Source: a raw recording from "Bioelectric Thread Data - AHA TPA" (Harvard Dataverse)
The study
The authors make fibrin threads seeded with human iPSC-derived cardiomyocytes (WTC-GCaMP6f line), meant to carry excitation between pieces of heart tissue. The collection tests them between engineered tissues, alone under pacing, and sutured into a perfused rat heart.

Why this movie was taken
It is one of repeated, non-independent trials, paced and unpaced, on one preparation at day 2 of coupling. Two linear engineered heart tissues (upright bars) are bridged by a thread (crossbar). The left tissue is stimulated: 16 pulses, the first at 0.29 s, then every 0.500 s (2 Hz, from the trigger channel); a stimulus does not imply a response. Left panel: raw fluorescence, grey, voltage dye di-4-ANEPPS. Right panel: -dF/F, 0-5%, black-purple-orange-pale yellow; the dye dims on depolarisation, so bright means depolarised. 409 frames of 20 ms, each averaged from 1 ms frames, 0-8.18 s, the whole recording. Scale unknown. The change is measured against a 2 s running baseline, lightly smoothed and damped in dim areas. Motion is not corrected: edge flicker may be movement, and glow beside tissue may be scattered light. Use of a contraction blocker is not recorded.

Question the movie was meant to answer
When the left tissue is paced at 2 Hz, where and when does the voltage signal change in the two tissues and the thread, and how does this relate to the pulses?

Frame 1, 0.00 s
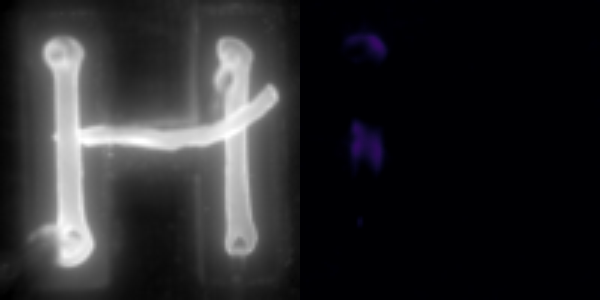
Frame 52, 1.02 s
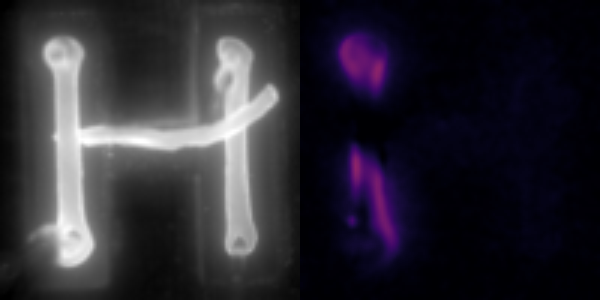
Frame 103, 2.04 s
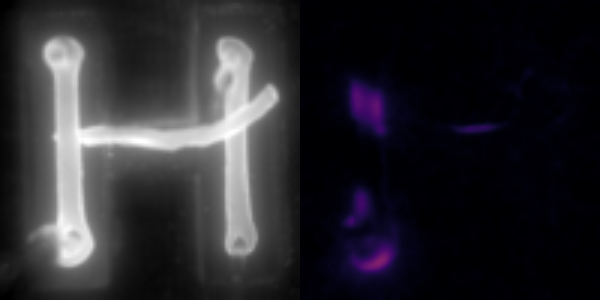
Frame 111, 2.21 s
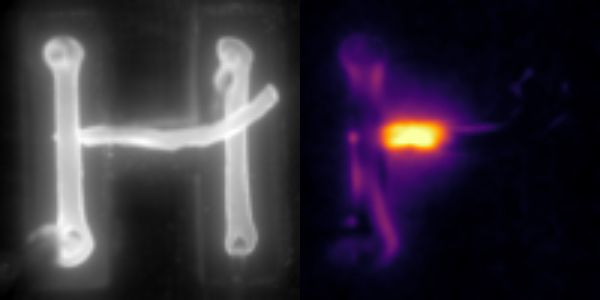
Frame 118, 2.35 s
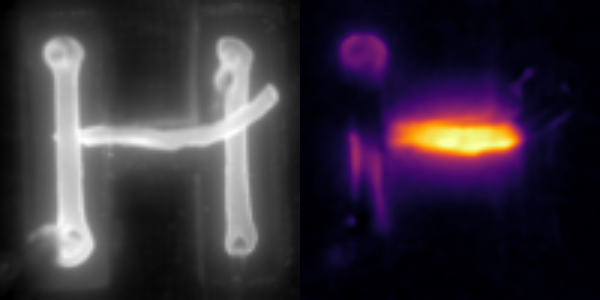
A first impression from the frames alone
The weak left contact acts as a rate filter: the left tissue fires every 0.62 s, but the thread and right tissue fire only twice, five cycles apart. Seen: about twelve left waves pass, with only two thread beats about 3.1 s apart. Each thread beat runs the full bridge and is followed by a right-tissue beat at the same delay. Four waves between them fail although the thread has recovered. Ignition follows the preceding pulse by different intervals but keeps its phase to the left wave. Inference: block lies at the entrance, not along the thread or at its exit. A contact with recovery much slower than the action potential, or entrained thread automaticity, would both give this. Such a bridge would shield distal muscle from a fast rhythm, but also fail as a 1:1 conductor.

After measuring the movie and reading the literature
Heart-thread bridge passes every fifth or sixth beat
In one preparation filmed twice, a strip of lab-grown heart tissue beat about every 0.6 s, but the cell-seeded thread joining it to a second strip fired only once per five or six beats, apparently in step with the fast rhythm; why those particular beats got through is untested.

First, what is missing. The left contact was never driven at stepped rates, the left tissue was never silenced, and each paced recording lasts 8 s. All movies are one preparation. Cause is therefore inferred.

The observation stands. In 048 the left tissue carries a regular wave every 0.61 s, not locked to the 0.50 s pulses. Of 13 evaluable waves, 2 are followed by a thread beat; in 047 it is again 2 of 13 (one further beat was under way at the start). So 22 of 26 fail. All five thread beats cross the bridge and excite the right tissue. In 17 of 17 failed slots the thread shows at most 0.13% against nearly 4% in a real beat. Failure is at the entrance, as the first reader said.

Thread beats keep step with the left rhythm: one interval of five cycles in 048 and two of six in 047, each within about 0.05 cycle. Chance would give this about once in a thousand, but the test is post hoc and rests on three intervals. '5:1' itself rests on one interval.

The rate filter is plausible, not shown. For it: unpaced, 12 of 12 left-led beats reach the thread, down to 1.16 s apart; at the opposite contact 8 of 8 pass at 1 Hz and 11 of 12 at 1.5 Hz, with delay lengthening before one drop. Against it: fast and slow states are separate trials, and the left tissue's signal is less than half its unpaced size (1.3 against 2.9%) and still looks low in the later 1 Hz trial. A weakened source could cause the block without rate.

What releases the fifth or sixth wave is open. Slow recovery is challenged by conduction at 1.16 s and by ignition 0.25-0.30 s late, when the contact has nearly repolarised. Entrained automaticity fits the interval but not the missing diastolic rise: thread drift equals right-tissue drift. I had preferred that drift and withdraw it.

Processing cannot have made the pattern: it is present in raw fluorescence, and the whole recording was used. But 20 ms averaging limits timing, the 2 s baseline hides slow change in the colour panel, 8-bit raw values limit small signals, and projection mixes thread end and tissue at the overlap.

Nearest opened paper: PMC12477673, 2:1 to 4:1 coupling of human engineered tissue to rabbit heart with the same ambiguity. New here is a thread bridge, mapped entrance failure and higher ratios, in one preparation.

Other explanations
1) Uncoupled thread pacemaker. Three intervals (one in 048, two in 047) lie within about 0.05 cycle of integers; simulated chance 0.1%. The test was chosen after seeing the data and n=3. About 4%.
2) Entrained thread automaticity. For: 3.1-3.5 s intervals are close to unpaced intervals (1.2-3.1 s) and to 0.34 Hz in isolated hiPSC EHTs; late ignition. Against: no diastolic drift or late rise at x>=27. About 30%.
3) Slow-recovery entrance block. For: rate comparison, latency rise, Wenckebach-like sequence at the other contact. Against: passes 1.16 s intervals; no progressive thread response across failed waves. About 50%.
4) Trial-to-trial loss of source strength (electrode, heating, damage) rather than rate. For: halved left signal, still low in 055. Against: thread-to-tissue conduction through this contact remained 1:1 at 1 and 1.5 Hz, though in the opposite direction. Competes with rate as cause: about 25-30%; it does not exclude 2 or 3.
5) Block inside the thread or at the exit: against, 5 of 5 beats cross and exit. About 2%.
6) Direct ignition by pulses: preceding-pulse delays 0.28, 0.38, 0.12, 0.16 s. About 2%.
7) Display or motion artefact: about 2%; raw signal 4-6% travels along the thread in all five beats.

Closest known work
Nearest opened: PMC12477673 (passages). hiPSC mini-EHTs implanted in rabbit hearts follow the host at 2:1 to 4:1 with near-constant delay (89 +/- 50 ms); Wenckebach-like delay in at least one; field-effect entrainment of a spontaneously active graft proposed. Same: integer coupling of slow hiPSC tissue to a fast neighbour, with conduction versus entrainment ambiguous. Left as new: a cell-seeded thread bridging two human tissues, block mapped by voltage dye to the entrance, 5:1 and 6:1 ratios, one preparation.
PMC12900431 (passages): N:M locking of paced hiPSC-CM spheroids, modulated parasystole; no bridge.
PMC5874259 (passages): review of source-sink mismatch causing rate-dependent functional block at isthmus boundaries; infarct border zone, not engineered tissue.
PMC6004416 (passages): hPS-CM on fibrin microthreads, conduction velocity; none of the passages read covers tissue coupling.
PMC6864514: search abstract only, not opened; pacemaker source-sink mismatch.
Wenckebach block at weak coupling is established knowledge; searches 10, 18, 21, 24, 25 found no open paper on thread bridges.

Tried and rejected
Diastolic drift of the thread towards threshold: not found at x>=27; earlier preference withdrawn. Reentry around the lower post: lags around it span only about 0.1 s of 0.61 s; origin of the fast rhythm unknown. Pulse capture of the left tissue: regular, unlocked intervals; higher vector strengths at rows 50-82 in 047 (0.18-0.36, rows 50-55 and 82) and 0.20 at row 50 in 048 come from traces distorted by thread light or the hot spot. Thread response on failed waves: none in 17 of 17 slots. Delay matching to the far tissue in 055/057 left gaps and is not used.

